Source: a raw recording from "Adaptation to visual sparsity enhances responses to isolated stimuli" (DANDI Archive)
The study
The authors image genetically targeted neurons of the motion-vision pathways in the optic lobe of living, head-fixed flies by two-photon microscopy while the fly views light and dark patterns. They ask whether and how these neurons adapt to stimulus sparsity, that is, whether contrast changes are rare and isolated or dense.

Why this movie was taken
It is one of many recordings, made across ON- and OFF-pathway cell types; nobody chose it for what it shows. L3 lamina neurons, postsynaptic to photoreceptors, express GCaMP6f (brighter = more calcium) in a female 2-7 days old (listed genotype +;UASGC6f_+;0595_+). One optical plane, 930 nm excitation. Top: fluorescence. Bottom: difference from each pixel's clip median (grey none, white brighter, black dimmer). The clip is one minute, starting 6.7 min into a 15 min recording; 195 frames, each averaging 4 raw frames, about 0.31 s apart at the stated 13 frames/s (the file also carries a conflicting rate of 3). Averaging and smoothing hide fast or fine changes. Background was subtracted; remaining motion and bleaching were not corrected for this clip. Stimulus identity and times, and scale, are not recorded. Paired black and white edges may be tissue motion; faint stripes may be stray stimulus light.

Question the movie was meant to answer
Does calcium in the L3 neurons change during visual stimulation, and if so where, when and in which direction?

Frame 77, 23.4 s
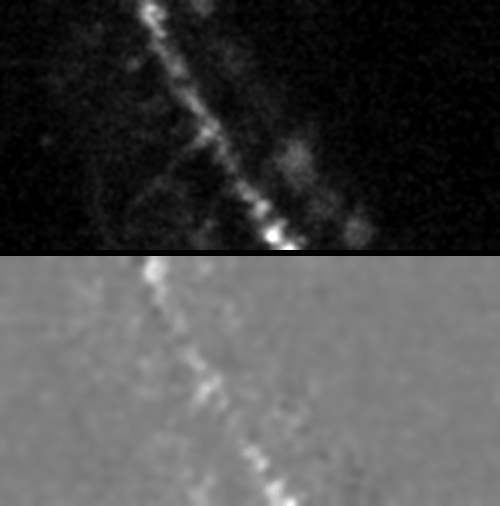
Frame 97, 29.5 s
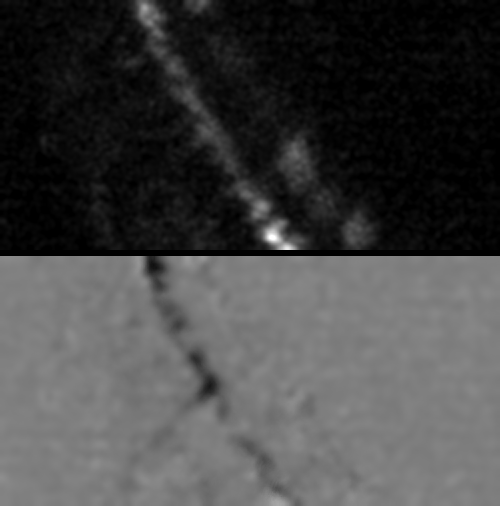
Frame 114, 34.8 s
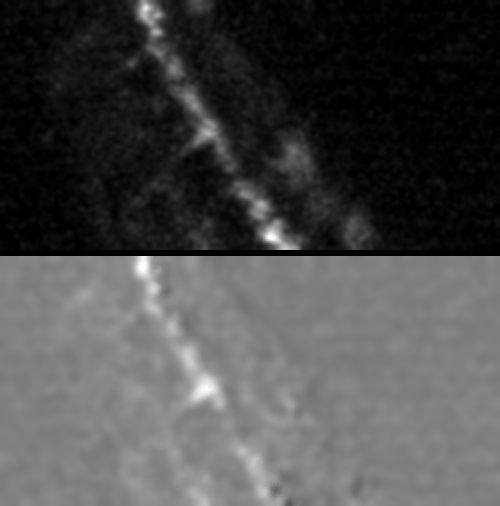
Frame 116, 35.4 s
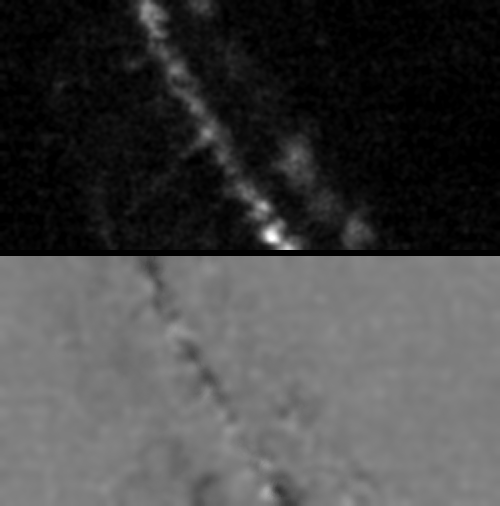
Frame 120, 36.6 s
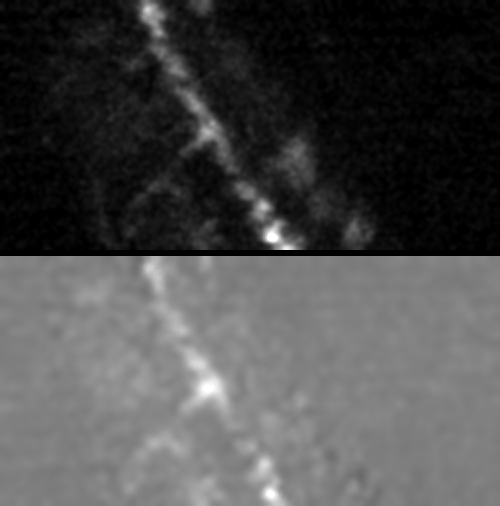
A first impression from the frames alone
Diffuse labelled signal on the spur side leads or exceeds the terminal row at several transitions. At 16.3 s and 29.8 s the haze and spur-side processes are bright while most of the row is near median. At 54.2 s they overshoot while the row has only returned to about median, and the row's rise follows at 54.5 s. After 15.1 s and 36.6 s they fade before the row does. L3 terminals should end in M3, so a separate, faster compartment on one side is not explained by the background. It could be finer L3 processes with faster calcium clearance, off-target neurons in the driver line, or a neuropil or state signal. A short focus excursion is the main rival, but the rounded structures barely change at these moments.

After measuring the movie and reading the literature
Haze beside L3 terminals is briefer than terminals
In three of three flies whose L3 visual neurons carry a calcium sensor, faint labelled tissue beside the bright row of nerve endings gave a briefer signal than the row, dimming sooner and in two flies also brightening sooner; which cells make it is untested, though other neurons marked by the same genetic label are the likeliest source.

L3 neurons carry photoreceptor signals into the medulla, where their endings form one bright row. The first reader noticed dim haze and thin processes beside the row that seemed to lead it. All five named events are in the pixels; at 16.3 s, for example, haze is 55% above its median while the row sits at its median.

The difference holds throughout the clip and in three of three L3 flies (asymmetry 0.36, 0.26 and 0.45, each interval excluding zero), and for 21 of 21 patches compared with the row segment facing them. It is better described as a briefer signal than as a lead. When events are chosen on the row, haze is ahead in 31 of 38 falls and 25 of 32 rises; in one fly the rises are 5 of 9, so earlier onset is not shown there. Nor does haze generally exceed the row: on a common scale it is clearly above in 25 frames and below in 23. One fly's asymmetry differs between halves (0.73 and 0.19). The Mi1 and Tm1 movies, weak controls, show no such zone in 0 of 3, although one Mi1 arbour has a small internal lag of 0.11.

Could processing create it? Averaging four raw frames and smoothing hide the true delay, but both treat haze and row alike. The result is the same without registration, and excerpting cannot explain its presence in three separate clips. A static distortion gives only 0.03-0.07. Axial movement cannot be fully excluded. Pooling of a moving stimulus accounts for up to half the asymmetry in the main clip and little in the others.

What makes the haze is untested. I favour additional neurons in the 0595 line, at about 55%. L3 calcium is known to be sustained and L2 transient (PMC8967382), so briefer neighbours would be ordinary. The evidence for identity is weak: rounded, cell-body-like structures share the haze's residual in the main fly, but this shrinks after subtracting surrounding light and at most one of four such structures in the other flies shows any (0.12). Faster L3 side processes and spatial pooling remain live rivals.

The first reader's account needs two corrections: a strip on the opposite side is also fast, and the rounded structures do brighten at 16.3 and 29.8 s.

The source paper could not be opened; its abstract is silent. What is left as new is a practical note: in these three recordings, regions that include the haze would make L3 look more transient than its terminals are.

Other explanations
1. Fine L3 processes with faster clearance than terminals (about 20%; untested). For: spur has intermediate kinetics (asymmetry 0.16) and joins the row; rounded structures fail to share the fast signal in two flies. Against: haze reaches 35-125 px from the row, mostly unconnected at this resolution.

2. Spatial pooling of a moving stimulus by wide-field cells or tissue from other columns (about 18% as main cause, probable contributor). For: in rec_16123819 the response sweeps along the row and haze lights at frame 154 while the upper row is dark; pooling gives 0.19 of 0.37 in the main clip. Against: 0.07 of 0.27 and 0.05 of 0.46 elsewhere; lead over the facing segment in 21 of 21 patches.

3. Focus or motion (about 5%). For: rounded structures brighten at frames 54 and 98; axial motion cannot be excluded without a marker. Against: in-plane shift at 54 and 98 at most 0.2 px, haze r with y shift 0.13; unregistered result the same in 3 of 3.

4. Stray stimulus light or background subtraction (about 1%). Empty-field r with haze: 0.03 or -0.10 in main, but 0.32 in rec_16123720 and -0.32 in rec_16123819, opposite signs and so not a consistent source.

5. Static saturation or supralinearity (about 1%). Surrogates give only 0.03-0.07.

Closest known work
Nearest: PMC8967382 (opened): calcium at axon terminals, L3 sustained, L2 transient, L1 both. Same: L3 slower than other visual neurons. Differs: one cell type per driver, terminals only; L3 imaging used MH56-Gal4 while 0595-Gal4 was used for L3 behaviour, with no reason given in the passages read. Left as new: only the description that recordings from the 0595 line contain a second, briefer compartment beside the row, in 3 of 3 flies.

PMC12672718 (opened): model fitting sustained L3, Mi4, Mi9, Tm9 and transient L1, L2, L4, Mi1, Tm1-4; no imaging of a second compartment.

PMC8371135 (opened): Tm9 sustained, Tm4 transient; no 0595 or L3 compartments.

PMC7485980 (opened): L2 terminal calcium; no L3 kinetics in the passages read.

PMC13211874 (opened): no relevant passage.

Silies et al. 2013, cited in PMC8967382 for the 0595 line, was not found and not read.

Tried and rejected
- In-plane motion: registration and y-shift covariate do not alter the result.
- Static nonlinearity: rejected.
- Stray light: unlikely.
- Same-frame spatial pooling: up to half in the main clip, little elsewhere.
- Cell-body test of off-target identity: weakly positive in the main fly, not repeated in the other two.
- First row outline in rec_16123819 missed the row, discarded and redone. A check stopped with an error and was rerun as a check.
- Not possible: 13 Hz frames, red reference, z-stack, driver map, stimulus times.

